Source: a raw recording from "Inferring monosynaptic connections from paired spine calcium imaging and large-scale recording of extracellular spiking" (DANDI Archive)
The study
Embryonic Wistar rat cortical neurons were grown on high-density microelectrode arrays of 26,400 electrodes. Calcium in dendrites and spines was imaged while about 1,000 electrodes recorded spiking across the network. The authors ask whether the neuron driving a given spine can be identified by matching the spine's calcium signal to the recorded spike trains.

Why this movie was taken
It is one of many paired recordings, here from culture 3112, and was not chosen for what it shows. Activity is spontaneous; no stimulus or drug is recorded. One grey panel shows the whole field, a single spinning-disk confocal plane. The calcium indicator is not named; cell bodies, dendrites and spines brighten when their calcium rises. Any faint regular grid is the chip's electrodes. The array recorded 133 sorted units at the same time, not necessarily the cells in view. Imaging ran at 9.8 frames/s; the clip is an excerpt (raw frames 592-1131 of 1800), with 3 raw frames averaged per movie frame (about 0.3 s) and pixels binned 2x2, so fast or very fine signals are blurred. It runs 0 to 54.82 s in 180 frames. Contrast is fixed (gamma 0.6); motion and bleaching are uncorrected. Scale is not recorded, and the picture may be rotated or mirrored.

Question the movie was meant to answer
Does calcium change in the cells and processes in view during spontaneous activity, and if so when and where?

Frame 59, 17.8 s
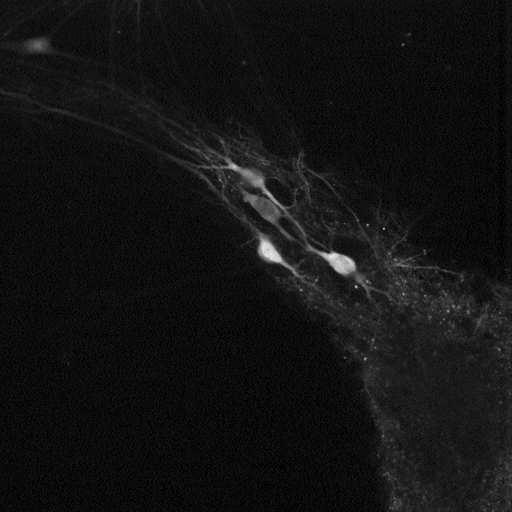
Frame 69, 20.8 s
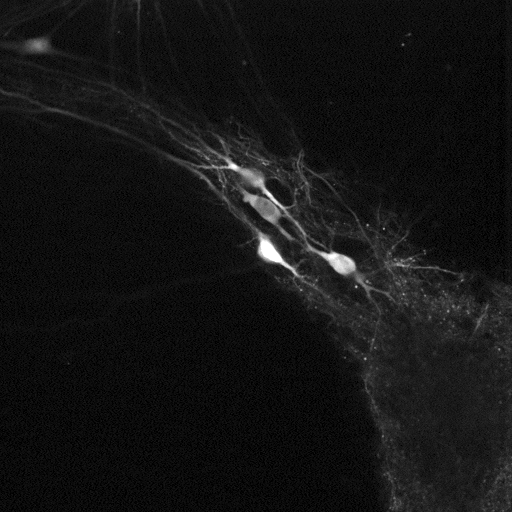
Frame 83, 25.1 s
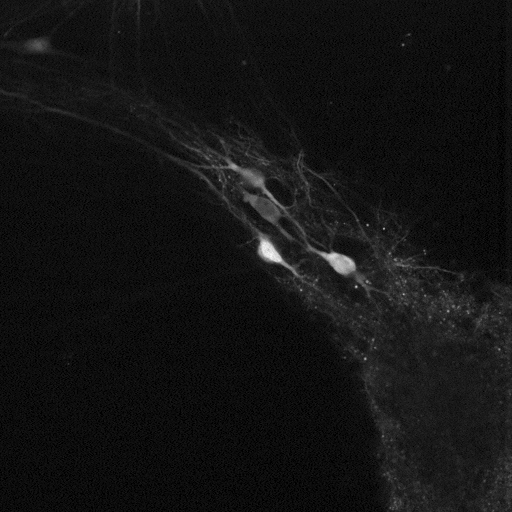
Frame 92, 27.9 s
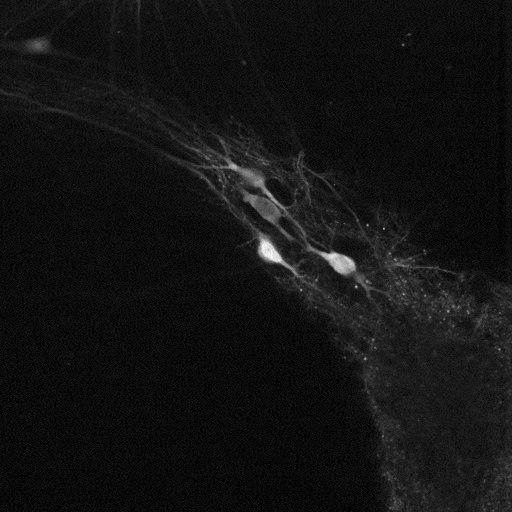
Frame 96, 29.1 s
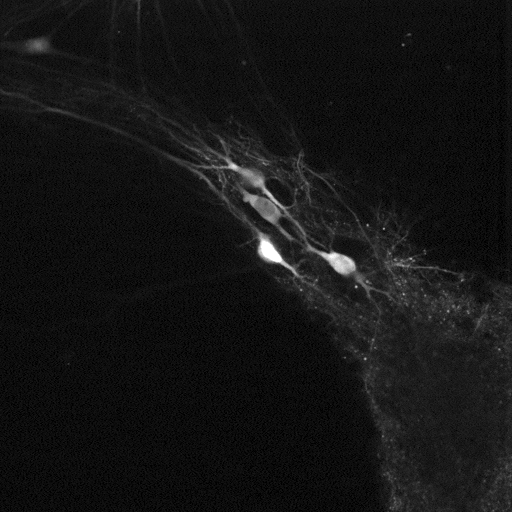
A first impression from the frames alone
A partial network event separates one subset of cells and fibres from the shared circuit. Frames and notes: near 23 s the outer bright neuron returns to saturation. Its process across the chip lights, and winding or punctate fine fibres in the bundle brighten clearly. The upper dimmer soma, the neuron with the visible nucleus and the soma near the mass hardly rise, and the blurred cell does not. The array counted 516 spikes against about 1,240-1,660 in the shared bursts up to then. A full burst follows about 2.5 s later. Inference: the culture may contain a strongly coupled subgroup that can fire without igniting the whole network, or inhibition may hold the neighbours back. It is the best event here for linking fibres to this cell or its partners, because shared bursts light everything together.

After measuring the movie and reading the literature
Weak network burst lights only some nerve cells
In a dish of rat brain cells that usually flash together, one weak burst lit one of five visible nerve cells, and some fibres, at about a third to three-fifths of the usual strength (the cell body itself was too bright to measure exactly), while the other four cells responded at a quarter or less, probably an undersized version of the normal burst.

What cannot be tested comes first. Unit spike trains were not supplied, so I cannot say whether a distinct set of the 133 units fired, and with no drug or stimulation any mechanism is inference.

What is seen. In 1 of 13 listed bursts, at 23 s, 1 of 5 visible neurons responds well and 4 of 5 weakly or not. Part of the contrast came from calcium still decaying from the 19.8 s burst. After correcting for it, the outer neuron's dendrite reaches 0.56 of its usual response, four neighbours 0.00-0.23, and the fibres and bundle arc 0.31-0.44. The outer soma is saturated, so its 0.77 is an upper bound. Half of all active pixels (52%, uncorrected) fall below a fifth of their usual response, which happens in none of seven full bursts. Uniform scaling of the cells in view is therefore excluded.

Could processing have made it? Drift and duplicate frames are excluded. Averaging three raw frames and a single optical plane cannot create a difference between neighbouring cells in one event, but averaging hides any firing order within 0.3 s and the plane hides cells above and below. Saturation and carry-over bias the size, not the presence, of the difference. The excerpt limits the count: 540 of 1,800 raw frames, one strong event.

What it means. Undersized bursts recruit cells unequally: participation follows spike count in both fields of culture 3112 (rho 0.78 and 0.84), and cell ranking is partly reproducible (Kendall W 0.71-0.80). But the order is not fixed. The nucleus cell goes from 0.13 at 23 s to the top, 0.89, at 25.3 s, and a cell in the second field joins at 977 spikes but not in the two smaller events. This favours a shortened common burst over a private subgroup, without excluding the subgroup.

Incomplete recovery is a plausible reason for small bursts in this culture: 8 of 8 bursts after 3.7 s or less are small and 15 of 15 after longer pauses are large. It does not explain why 23 s was the smallest, since 25.3 s was larger after a shorter pause, and among this movie's five short intervals the trend reverses without significance (rho -0.6, p 0.28). The rule is significant in only 1 of 4 other cultures.

Interval-dependent bursts are known in such cultures, as are fatigue-weakened bursts and smaller bursts on fewer electrodes. What remains new is only the cell-level picture. The source paper was not found. The deposited unit trains could settle whether the same units fire in each small burst.

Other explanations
1) Distinct strongly coupled subgroup that can fire alone (first reader): about 15%. For: high contrast at 23 s, and the ordering is partly variable, so distinct ensembles are not excluded. Against: the same structures join all full bursts, participation grades with size, three of four neighbours respond weakly, and no onset lead (fine-process first-frame fractions 0.74 vs 0.67 at 15.0 s, 0.46 vs 0.36 at 34.1 s, but 0.60 vs 0.72 at 23 s).
2) Inhibition holds neighbours back: about 10%. Untested; no cell types, voltage or drug. Published response modulation by prior bursts persists with GABA-A blocked, so inhibition is not required.
3) Detection nonlinearity or calcium carry-over makes weakly firing cells look silent: about 10% as sole cause, partly true. Decay correction lifted neighbours from 0.04-0.09 to 0.13-0.23, but did not close the gap to the outer dendrite's 0.56.
4) Uniform scaling of the cells in view: rejected. Scaling across the 133 units is untested.
5) Drift, focus change or splicing: rejected.

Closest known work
Nearest opened: PMC3240185 (read in full). Rat cortical cultures on MEAs; the preceding interval best predicts the next burst's length, attributed to depression and recovery; response modulation persists under GABA-A block. Same: interval rule. Differs: burst length at 60 sites, no imaging of which cells drop out.
PMC3795681 (passages): under bicuculline later network spikes in a series 'tend to be weaker due to fatigue mechanisms', otherwise all-or-none. Differs: no map of participation.
PMC1420316 (passages): variable burst sizes; spike count closely tracks number of participating electrodes. Differs: electrodes, not cells.
PMC4815764 (passages): burst classes share partly similar sub-population sequences. Differs: order, not failure to join; no imaging.
PMC3704672 (read in full) and PMC5567348 (passages): leader neurons recruited first. Differs: timing-based; no lead found here.
Left as new: only the picture of somata and fibres differing in participation in one small burst.

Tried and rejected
Strict nesting and a fixed drop-out order: withdrawn after decay-corrected cell-by-cell ranking. The pixel-level containment in rec_15975309 (all pixels above 0.5 at 371 spikes also above 0.5 at 463, base 0.41) holds only for that pair of events. Raw neighbour fractions of 0.07-0.12: replaced by decay-corrected values. Leader test: no lead; an apparent lead in a check mixed somata with fine processes. NMF with five parts: one part dominates at 23 s and is relatively large at 37.8 and 54.3 s; two of the five were slow drift. Statistics for rec_15975307: not used (misaligned at 9.7, 12.1, 32.7 s). A check's last printed test was cut off and is not used.

